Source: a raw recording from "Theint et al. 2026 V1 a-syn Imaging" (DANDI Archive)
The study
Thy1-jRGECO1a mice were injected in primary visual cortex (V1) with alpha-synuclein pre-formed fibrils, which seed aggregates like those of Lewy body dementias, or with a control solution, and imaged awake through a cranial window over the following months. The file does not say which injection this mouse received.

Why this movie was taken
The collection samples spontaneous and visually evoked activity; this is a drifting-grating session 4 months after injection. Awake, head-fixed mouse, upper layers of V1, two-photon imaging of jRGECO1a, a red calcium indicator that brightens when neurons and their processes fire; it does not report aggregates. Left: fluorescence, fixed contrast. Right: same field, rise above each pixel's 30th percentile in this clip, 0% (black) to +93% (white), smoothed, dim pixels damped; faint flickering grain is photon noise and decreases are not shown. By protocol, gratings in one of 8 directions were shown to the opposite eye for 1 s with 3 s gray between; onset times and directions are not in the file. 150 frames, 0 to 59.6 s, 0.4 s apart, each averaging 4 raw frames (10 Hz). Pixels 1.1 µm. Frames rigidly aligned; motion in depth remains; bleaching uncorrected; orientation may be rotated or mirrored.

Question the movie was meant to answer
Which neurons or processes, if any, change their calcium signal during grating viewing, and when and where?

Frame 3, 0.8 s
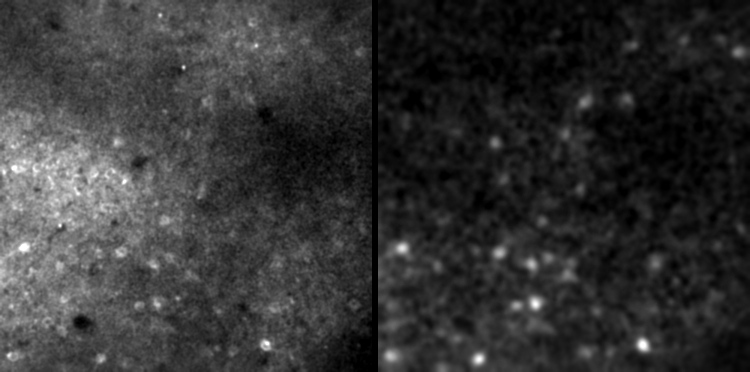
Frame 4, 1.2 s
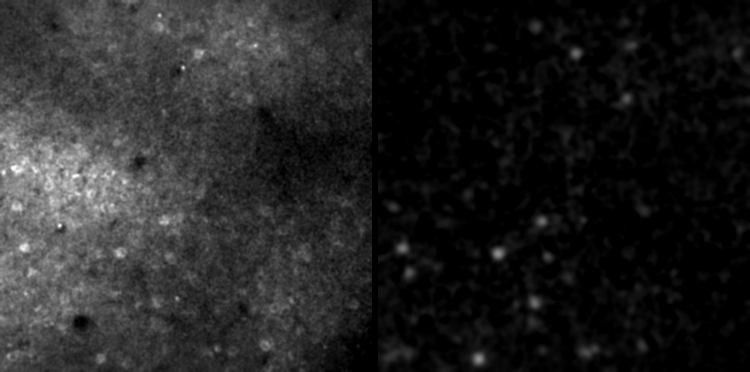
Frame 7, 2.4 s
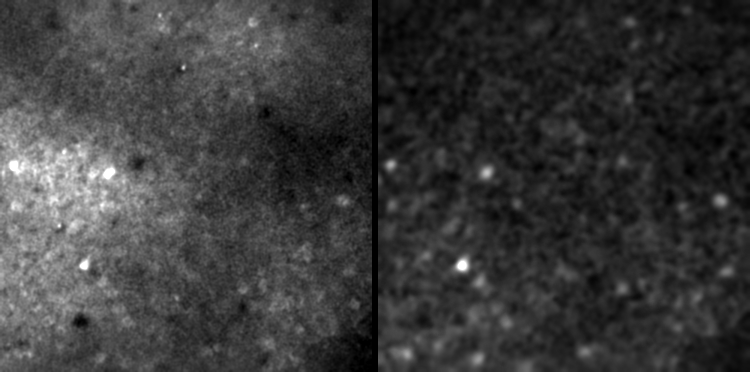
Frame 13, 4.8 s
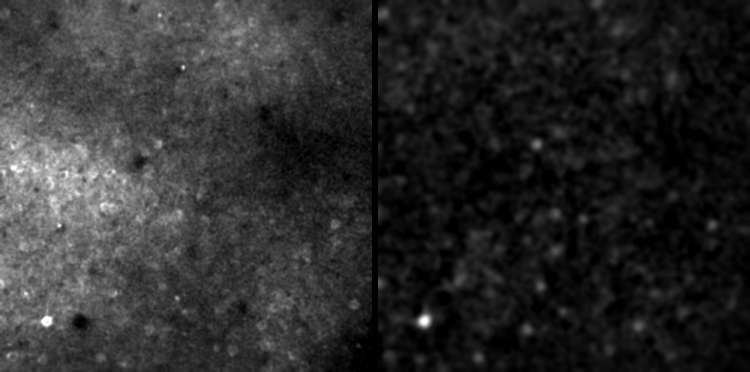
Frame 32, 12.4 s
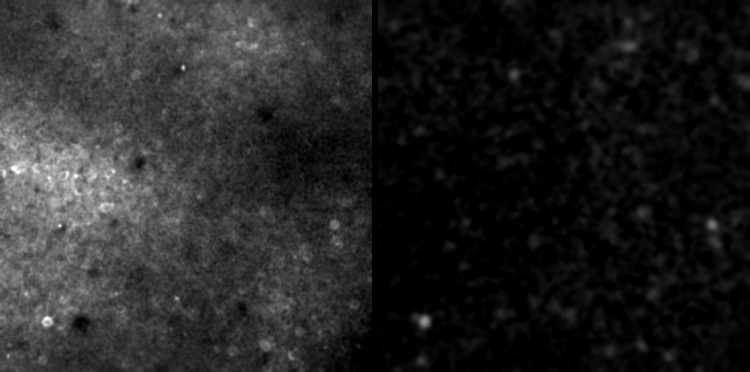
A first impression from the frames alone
The reactivating ensemble also seems partly active at the start, giving three events about 16 s apart. At 0.8-1.2 s spots appear that match the upper cell of the mid-field pair, the soma below it and a lower chain member. The same places light at 14.8-16.8 s and at 31.6-32.0 s, so the intervals are about four 4 s cycles each. The notes recognise only the last two events. If eight directions were shown in 45-degree order, 16 s would bring the opposite direction with the same orientation, which would recall orientation-tuned cells. That order is a guess. The group is not evident when next expected near 47.6 s, which is a trough, so the match is incomplete.

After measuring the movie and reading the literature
Two cells fire early; 16-second rhythm not shown
Two of the four nerve cells checked in this one movie light at the start and again near 15-16 and 32 seconds, but the larger group they belong to is not clearly more active at the start than its neighbours, and a repeat every 16 seconds was not shown.

The tests that would settle this cannot be run: grating directions, onset times, running and raw 10 Hz traces are not in the files. The 16 s test that could be run is weak, since implanted 16 s responses were barely detected.

The start-of-clip spots are cells: rings in the displayed fluorescence, with stable registration and few crossings at off-cell points. Two of four named cells, the upper pair cell and the soma below, fire at the start, around 15-16 s and around 32 s; both fire at other times too. The lower pair cell is silent at the start. The low cell bright at the start is nearly silent at 31.6 s, when a different low cell lights.

Of 18 cells active in both later events, 4 were on at the start against 19 of 135 others, p=0.27, and no threshold from 3 to 5 SD made it significant. I first misread this as 3. In the reader's favour, 4 or more group cells were on in only 7 of 123 windows outside the events, and the start resembles 31.6-32.0 s (r=0.32). It does not resemble event 2 (r=-0.01 and 0.04). The group returned more clearly at 20 s, 6/18 against 2/135, off the 16 s grid. At 46-49 s none was on at 4 SD, though 4/26 were at 3 SD.

Population patterns recur with a 32 s excess in three of six movies and with a significant 16 s excess in none, though two come close at 16 s (p=0.058, 0.070). Eight 4 s trials make 32 s, so a repeating list is a natural inference, not shown. The 32 s excess survives removal of the 18 cells, but the 18 alone show it too (p=0.028), so some grating drive of the group remains possible. Events 2 and 3 do resemble each other (r=0.43), which a 16 s account would predict; so would shared arousal, untested.

Could processing have made it? Averaging four raw frames sets 0.4 s timing and can merge events. Each cell's baseline is the 30th percentile of this clip. The clip is 60 s of a 150 s recording, starting at raw frame 557, so the first event has no earlier baseline and three intervals cannot establish a period. The single optical plane hides other cells; motion in depth is uncorrected. These limit the timing claim more than the presence of the cells.

The nearest paper I opened, PMC8376248, already reports recurring and transient ensembles in awake mouse visual cortex. The source paper could not be opened. The claim kept is narrow: in one movie, 2 of 4 named cells fire in all three events; nothing new is left.

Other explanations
1. Opposite direction at 16 s recalls orientation-tuned cells (about 12%). For: events 2 and 3 overlap (18 against 12.4; r=0.43); three-cell mean autocorrelation 0.42 at 16 s, though two events dominate it; two other movies near threshold. Against: main 16 s excess p=0.22, 0 of 6 movies; start and event 2 do not match (r=-0.01, 0.04). The test is weak: implanted 16 s responses in 5-40 cells scored only z=0.9-3.2, so absence is not proved.
2. Same grating one list apart, start and 31.6 s (about 25% for some contribution, compatible with the best explanation). For: r=0.32, 11 shared cells. Against: lag is 30.8 s, and exact 32 s (frames 3-4 with 83-84) gives r=0.11; the named cells rank 68th, 105th, 86th and 139th of 153 for 32 s recurrence. Elsewhere in the cycle 14.8-15.2 s does recur at 46.8-47.2 s (r=0.38, 97.8th percentile), though not through the 18 cells.
3. Shared arousal or running. Fits co-activity at irregular times; untested.
4. Flicker, motion or noise (under 3%). Local ratio, registration and off-cell points argue against; motion in depth is not corrected.

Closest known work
PMC8376248 (passages opened) is nearest: coactive ensembles in layer 2/3 of awake mouse visual cortex, in spontaneous and grating-evoked 5 min sessions, some transient. Same: small co-active groups recur. Differs: one orientation, formal detection, no synuclein. Left as new: nothing supported; the 16 s spacing is not shown.
PMC8643497 (passages opened): fibril-seeded mice, higher pairwise correlation during whisking in somatosensory cortex. Differs: area, no gratings; our mouse's injection is unknown.
PMC9481246 (abstract opening only): behavioural state strongly modulates responses.
PMC6448874 (abstract opening only): orientation tuning to drifting gratings in mouse V1.

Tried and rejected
- First version's 3/18 and p=0.50: a misreading, replaced by 4/18, p=0.27.
- First version's 'the group carries no 32 s excess': wrong; group alone 0.153, p=0.028.
- Off-cell control of 150 points (3 crossings): replaced by 11,274 points.
- Whole-field brightness as a trial clock: phase profile not shared by the other movies.
- Removing each cell's 4 s phase mean: forces dips at multiples of 4 s; replaced by contrast with lags 2 s either side and trial-order shuffle.
- 12 s as the opposite-direction lag: p=0.026, 0.014, 0.032 in main, 295, 288, uncorrected over 13 lags and dependent on detrending. 20 s: p=0.008 in 295 and 0.028 in 5962, but 0.17 in main. Neither is claimed.
- Positive control: implanted 16 s signal weakly detected.

